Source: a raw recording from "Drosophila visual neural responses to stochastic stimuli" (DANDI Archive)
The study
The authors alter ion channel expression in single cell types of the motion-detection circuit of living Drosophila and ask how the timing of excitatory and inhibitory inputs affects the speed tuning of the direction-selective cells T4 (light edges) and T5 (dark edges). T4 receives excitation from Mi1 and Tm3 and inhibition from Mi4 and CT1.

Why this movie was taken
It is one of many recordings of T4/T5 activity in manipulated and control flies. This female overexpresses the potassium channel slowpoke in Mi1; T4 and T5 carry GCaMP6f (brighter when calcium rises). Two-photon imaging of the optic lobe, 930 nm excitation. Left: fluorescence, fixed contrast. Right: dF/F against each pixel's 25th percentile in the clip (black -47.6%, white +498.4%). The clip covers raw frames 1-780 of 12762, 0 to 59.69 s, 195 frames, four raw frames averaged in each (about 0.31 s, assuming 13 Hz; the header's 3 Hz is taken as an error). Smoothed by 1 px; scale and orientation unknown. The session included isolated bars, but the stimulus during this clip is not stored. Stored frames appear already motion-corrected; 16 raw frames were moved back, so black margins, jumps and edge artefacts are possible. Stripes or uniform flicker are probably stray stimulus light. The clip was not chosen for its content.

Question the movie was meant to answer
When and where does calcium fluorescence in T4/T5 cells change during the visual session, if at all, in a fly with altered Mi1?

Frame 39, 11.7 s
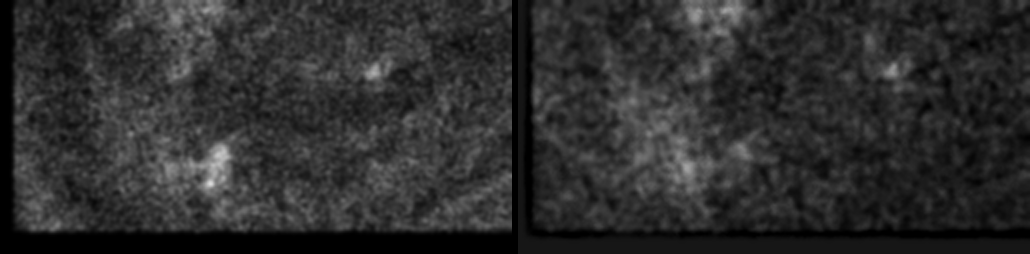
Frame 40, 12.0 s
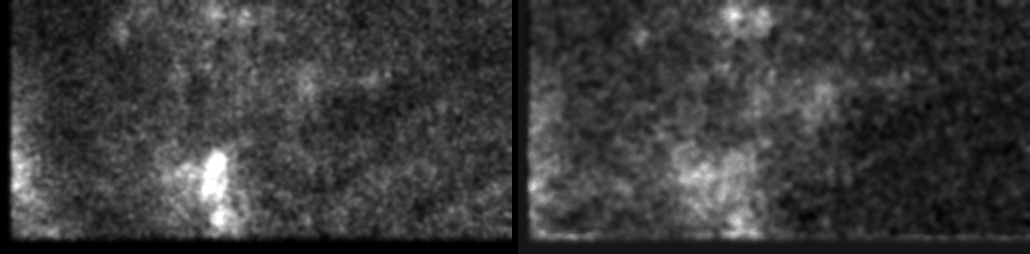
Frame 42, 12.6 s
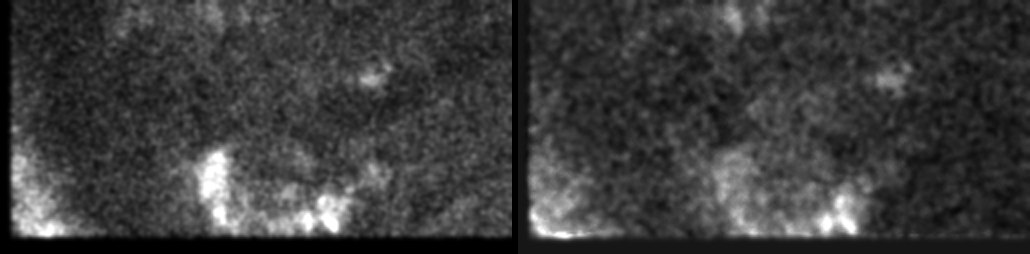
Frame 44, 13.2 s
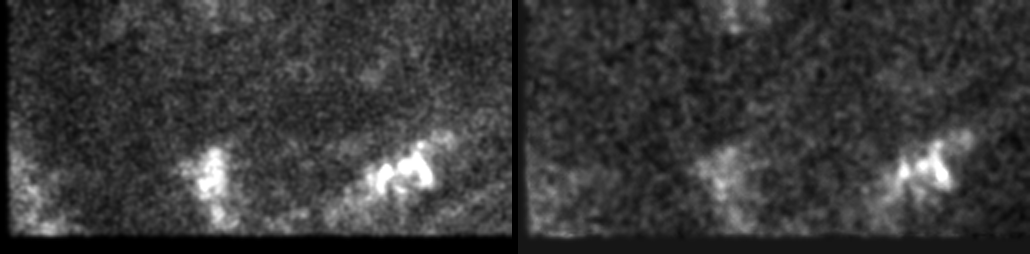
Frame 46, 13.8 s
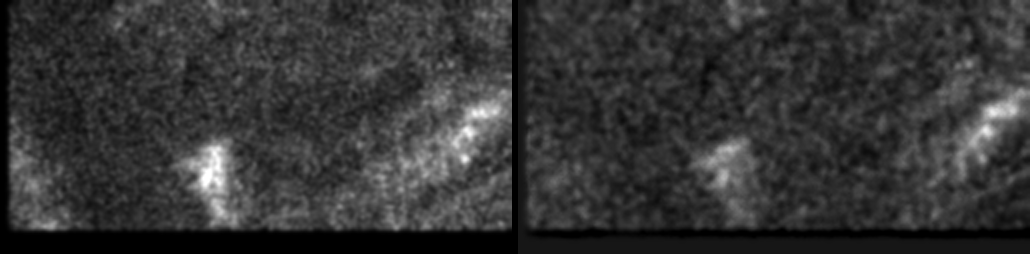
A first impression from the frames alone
Waves linked to screen brightening are compact and strong; waves linked to dimming are weaker, dispersed and followed by a longer tail. In the frames, the first and third waves give compact, high-dF/F clusters (13.2-13.5 s, 33.8-34.5 s). The second and fourth follow the same rows but as weaker, scattered branches (25.5 s, 45.8 s), and leave neuropil near the dark gap raised for 2-3 s. The field glow rises with the first pair and falls with the second. Inference: the pairs may be light-edge (T4) and dark-edge (T5) responses. This is notable because Mi1, the altered cell, directly excites T4, yet the putative T4 response is the stronger one. It may equally be normal for this plane, or due to terminals and dendrites being sampled differently.

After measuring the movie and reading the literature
Light edges outshine dark edges in motion detectors
In this altered fly, the brightest spots of calcium waves were about one and a half times stronger when the screen brightened than when it dimmed, but whole-region differences were small and flies of other genotypes mostly lean the same way, so the channel change need not be the cause.

What could not be tested comes first. The stimulus log is absent, each polarity-direction combination appears once, dark edges always follow light ones, and the only driver control is shaky. Cause is therefore inferred.

The four waves are best read as motion-detecting cells answering a moving-edge probe. Background light rises, falls, rises and falls on the same schedule in six of six flies. Waves 1 and 2 favour a lower row and tend to run left to right; waves 3 and 4 favour the neighbouring upper row and run right to left. As a held-out check I chose pixels from one polarity and measured the other: rows are shared within a pair in 4 of 4 comparisons here, one weakly, and in 20 of 24 over six flies. That is what lobula plate layers should do, each holding T4 and T5 terminals of one direction (established; PMC7069908). Cell and layer identity are inferred. 'The same rows' holds only within a pair.

The brightest pixels respond about 1.5 times more to brightening in 2 of 2 pairs, despite clipping that works the other way. Averaged over the region the ratio is only 1.15-1.19, and 1.05-1.18 by area. So light waves are more locally concentrated, not much larger overall. Spatial participation does not separate polarity, and half-width in strong blocks is 0.62 s throughout.

Slowpoke in Mi1 is not needed to explain it. Light leads in 11 of 12 fly-direction pairs by shared mask, 9 of 12 by region peak and 8 of 12 by area, including all four CT1-RNAi pairs by mask. This fly does exceed the one control, so a modest effect is not excluded. A strong T4 response is no paradox: changing Mi1's time course need not weaken T4 (inference).

Neuropil by the dark gap stays raised about 3 s in 2 of 2 dimming waves and 0.6 s in both brightening waves, with similar maps (0.61). Against a cellular reading: the second tail ends with the dimming, the first outlasts it by 1.5-2 s; the image is shifted 4.5 px in the second; the patch also has a tail after the first light wave; no other fly shows a matching map. Continuing stimulation plus indicator decay is the leading account.

Averaging four frames cannot create a polarity bias by itself, but a one-minute excerpt with one repeat could. The source paper could not be read. Light and dark edges are routinely used to sort T4 from T5. The finding is partly real and largely ordinary.

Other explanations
1. Glow or display effect (0.05): bias survives subtraction and clipping acts against it.
2. T4 and T5 sampled in different compartments, terminals v dendrites (0.1 for the rows; open for the gap neuropil): held-out masks show ON and OFF of a pair share a row, 4 of 4 here and 20 of 24 in all. Pixelwise ON and OFF peaks anticorrelate (-0.51, -0.49), but the mask selection forces some of that.
3. Order or adaptation (0.25 as a contributor): every dark edge follows its light partner; fully confounded.
4. Motion and focus (0.2 as a contributor to the amplitude bias): wave 4 contains displaced frames 150-151 and its tail is shifted; wave 2 follows frames 73 and 78. Against: CT1 movies also lean ON.
5. Mi1-slowpoke changes the T4/T5 balance (0.1): for, higher than the one control; against, CT1 ratios up to 1.99.
6. Tail: continued dimming over late receptive fields plus indicator decay (0.5; glow still falling for most of it); fly movement or focus (0.25; 4.5 px shift in OFF2 tail); persistent dark-edge calcium in another compartment (0.25; maps match at 0.61 across the two tails).

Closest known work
NEAREST: PMC7069908 (opened), a review of Maisak 2013: T4 answers light edges, T5 dark edges, one direction per lobula plate layer. Same: rows and polarity pairs. Left over: only the size of the ON bias in this preparation and the OFF tail near the gap, both untested as to cause.
PMC13211874 (opened): T4/T5 GCaMP6f terminals; sessions start with ON and OFF edges in four directions for ROI sorting; 370 T4 v 196 T5 cells in controls. Same stimulus logic. Differs: 20 deg/s, other manipulation.
PMC10522332 (opened): ROIs called T4- or T5-dominant by light v dark edges; no amplitude claim in passages read.
PMC10673857 (opened): T4 and T5 at dendrites prefer ON and OFF edges; colour question.
PMC6917495 (opened): T5 voltage dynamics similar to T4; speaks against a general seconds-long T5 tail, but electrical, not calcium.
PMC5047565 (opened): layered T4/T5 terminal maps with gratings; no polarity split.

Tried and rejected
Participation ratio: does not separate polarity. Longer decay in the rows: median half-width 0.62 s in every wave. Glow as cause: bias remained after subtracting the 10th-percentile block trace. Dark band as glow reference: carries its own transient at 12 s. Clipping: biased against the finding. Drift: under 2 px between quiet periods, but 2.5 px (upper field, OFF1) and 4.5 px (OFF2) during the tails, so motion is not excluded there. Mask dependence: region averaging shrinks the bias. OFF tail in other flies: no matching map. dF/F in the control unusable because black motion fill made baselines zero. Projection: single plane as far as recorded, so none known. Averaging four frames smears waves alike for both polarities unless edge speeds differ; it cannot by itself create a polarity bias but hides sub-0.3 s differences. Excerpting: 780 of 12762 raw frames, one repeat each, so a chance or order bias could come from the excerpt.

